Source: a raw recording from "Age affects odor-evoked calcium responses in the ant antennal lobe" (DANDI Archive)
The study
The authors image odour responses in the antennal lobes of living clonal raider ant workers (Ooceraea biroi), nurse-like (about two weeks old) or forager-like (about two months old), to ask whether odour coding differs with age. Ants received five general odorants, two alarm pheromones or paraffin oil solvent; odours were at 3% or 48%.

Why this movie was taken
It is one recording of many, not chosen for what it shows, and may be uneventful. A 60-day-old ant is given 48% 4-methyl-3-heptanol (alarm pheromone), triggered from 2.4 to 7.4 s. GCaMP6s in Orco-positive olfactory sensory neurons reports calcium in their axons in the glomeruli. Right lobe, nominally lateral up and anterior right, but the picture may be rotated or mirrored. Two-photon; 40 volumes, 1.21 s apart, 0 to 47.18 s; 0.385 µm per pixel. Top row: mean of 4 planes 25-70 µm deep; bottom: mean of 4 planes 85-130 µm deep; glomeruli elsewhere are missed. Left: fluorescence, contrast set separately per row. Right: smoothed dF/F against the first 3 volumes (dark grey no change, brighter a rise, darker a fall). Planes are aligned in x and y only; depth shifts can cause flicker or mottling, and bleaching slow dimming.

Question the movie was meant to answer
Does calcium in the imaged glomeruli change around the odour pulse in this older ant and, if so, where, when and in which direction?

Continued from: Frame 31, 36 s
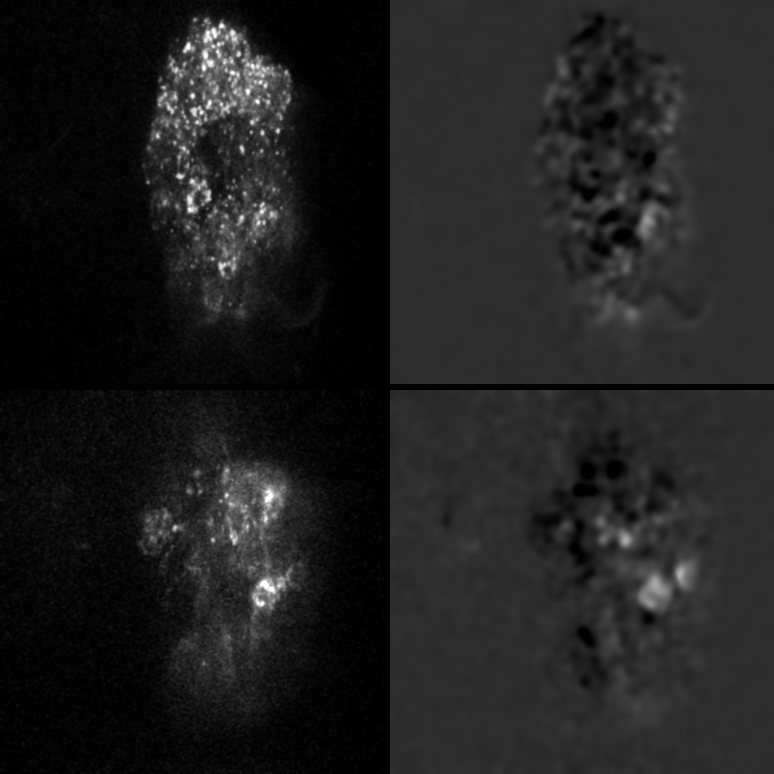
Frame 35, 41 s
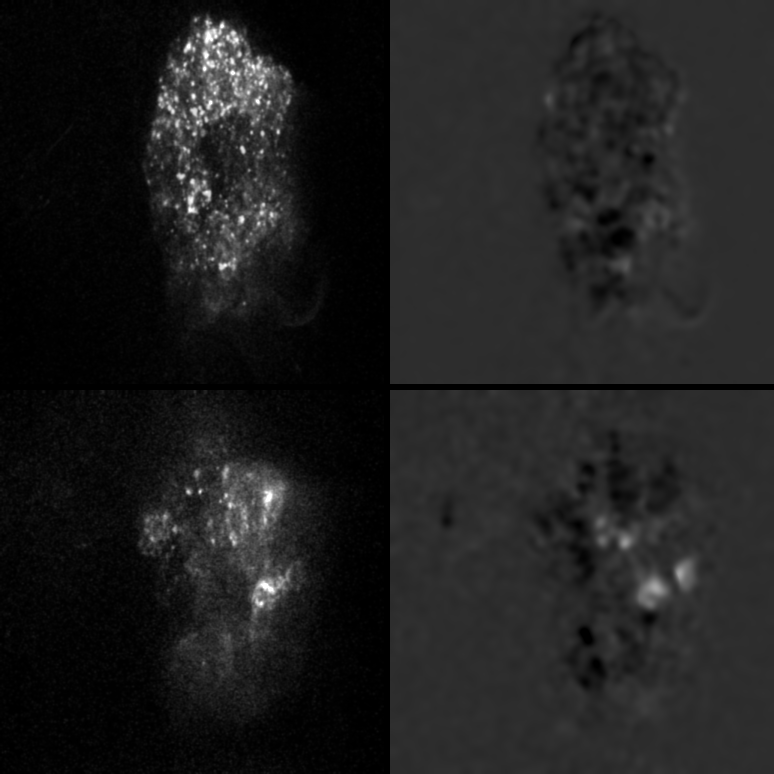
The receptor-neuron terminals in both deep anterior patches still read above baseline about 34 s after the trigger ended, and this is now a fairer comparison. The lobe drifts back toward its baseline depth over these 5 s: shallow dips ease steadily and deep lateral puncta return. Both patches survive that return, so the large displacement at 31 s cannot be their main cause, and lasting calcium remains likely. The main patch's average rise falls by about a quarter while the neighbour's ends little changed. Calcium may be clearing from the main patch, but the returning depth could also trim it; bleaching is a weak explanation, because lobe-wide fluorescence falls only by a percent or two.

The shallow anterior patch fades gradually and is almost gone by 41 s, following the drift as an optical contribution should. The shallow medial end slips from a rise to a dip while deep medial dips strengthen at 40-41 s, so realignment is incomplete. The brightest small deep central spot keeps brightening until about 38 s, then starts to fade. Its slow course is unlike the flicker and could be late calcium in one axon, but having appeared with the displacement it remains weak evidence for a response.

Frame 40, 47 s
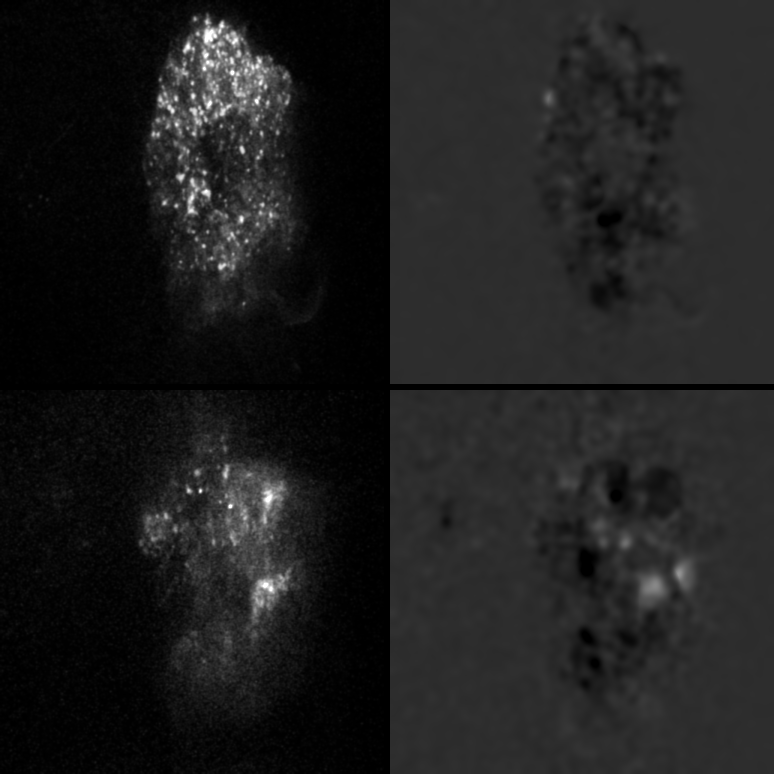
The receptor-neuron terminals in both deep anterior patches still read above baseline at the end, about 40 s after the trigger ended, but both rises have shrunk since 41 s and now stand at about 60% of their largest value, reached near 25-27 s. Calcium is probably clearing slowly. Remaining depth offset could contribute, whereas bleaching can explain little, since the rest of the lobe dims by only a percent or two over the same seconds. Recovery is incomplete and its rate uncertain.

The shallow medial end flashes at 44 s and drops below baseline by 45 s. GCaMP6s is unlikely to clear calcium so quickly, and deep medial dips ease in the same volume, so a brief depth movement is likelier than recruitment.

A rounded, glomerulus-sized dip sharpens at the deep lateral end beside a darker strip. Presynaptic inhibition or reduced firing is possible, but the dip emerged amid displacement, long after the odour.

Overall, the pheromone probably evoked a sparse, slow and prolonged calcium rise in one or two imaged glomeruli, with no convincing suppression. One recording without its solvent control cannot confirm this or show an effect of age.

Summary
Olfactory sensory neurons carry odour signals from the antenna to glomeruli in the antennal lobe. When odour opens their receptor-Orco channels, spikes bring calcium into the axon terminals, where GCaMP6s reports it.

From 0 to 2 s, before any expected odour effect, the terminals showed only mottled fluctuations. At 6-7 s, with the odour still on, terminals in one deep, nominally anterior cluster began to load with calcium, clearly so at 8 s. A smaller neighbour, dim at rest, started slightly later and nearly matched it in the change map by 10-11 s. The lobe held its depth closely from 2 to 30 s, while both patches grew until about 15 s and stayed high. They were highest around 25-27 s and had eased by about a fifth to a quarter at 30 s.

At 31 s the lobe apparently shifted in depth: deep lateral puncta vanished and widespread dips appeared, then eased from 35-36 s as the tissue drifted back. Both patches survived this return and shrank slowly to about 60% of their largest rise at 47 s. The rest of the imaged neuropil mainly flickered with movement, apart from a small deep central spot that brightened at 31-38 s and then faded. The likely response was sparse, slow and prolonged, with incomplete recovery.

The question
The movie answers partly. Calcium probably rises in one or two deep anterior glomeruli, starting at 6-7 s, more than 3 s after the trigger. The rise is clear at 8 s, has no counterpart at 0-5 s, and is still present at 28 s and 47 s. No glomerulus shows convincing suppression: the strong dips at 31 s arrive with displacement, and the late deep lateral dip is ambiguous.

An odour response is supported by the timing, by stable depth during the rise, and by two other older ants given the same odour, in which a similarly placed pair of deep patches rises at about 5-7 s. In this same ant, another trial of the pheromone and one of 3-hexanone also raise signal near the main cluster, amid strong lobe movement and, for 3-hexanone, with many other glomeruli. The main patch may therefore not be selective for the pheromone. The three-volume baseline, whose first two volumes lie at a slightly different depth, and unseen glomeruli limit certainty about size and extent. Without a solvent control, air flow cannot be excluded, and older ants alone cannot show an effect of age.

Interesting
First, the terminals' calcium outlasts the trigger by about 40 s. In clonal raider ants 4-methyl-3-heptanol attracts at first and then makes ants move away [PMC9941220]; lingering pheromone or persistent receptor-neuron firing could keep such a signal active. I am fairly sure it is largely biological, since it survives the realignment and the two other ants also respond for tens of seconds, though they recover further by 47 s. Odour-concentration measurements, antennal recordings, lower doses and a depth-stable calcium-insensitive label would separate the causes.

Second, the two patches recur as a pair with almost the same spacing and orientation in the two other ants, suggesting a fixed glomerular layout. Here the neighbour starts slightly later, but in the other two ants it keeps pace with the main patch, so the lag is poor evidence for a less sensitive receptor. Whether they are two glomeruli or parts of one is open; my confidence in two is moderate. Dense depth sampling with a dose series and anatomical reconstruction would test this.

Third, the main cluster appears at 31 s as terminals ringing a dimmer centre. Receptor axons may occupy the glomerulus's rim, as in honeybees. I am fairly sure of the ring but not of this cause, because an oblique cut could resemble it. High-resolution stacks with presynaptic and projection-neuron labels would show the arrangement.

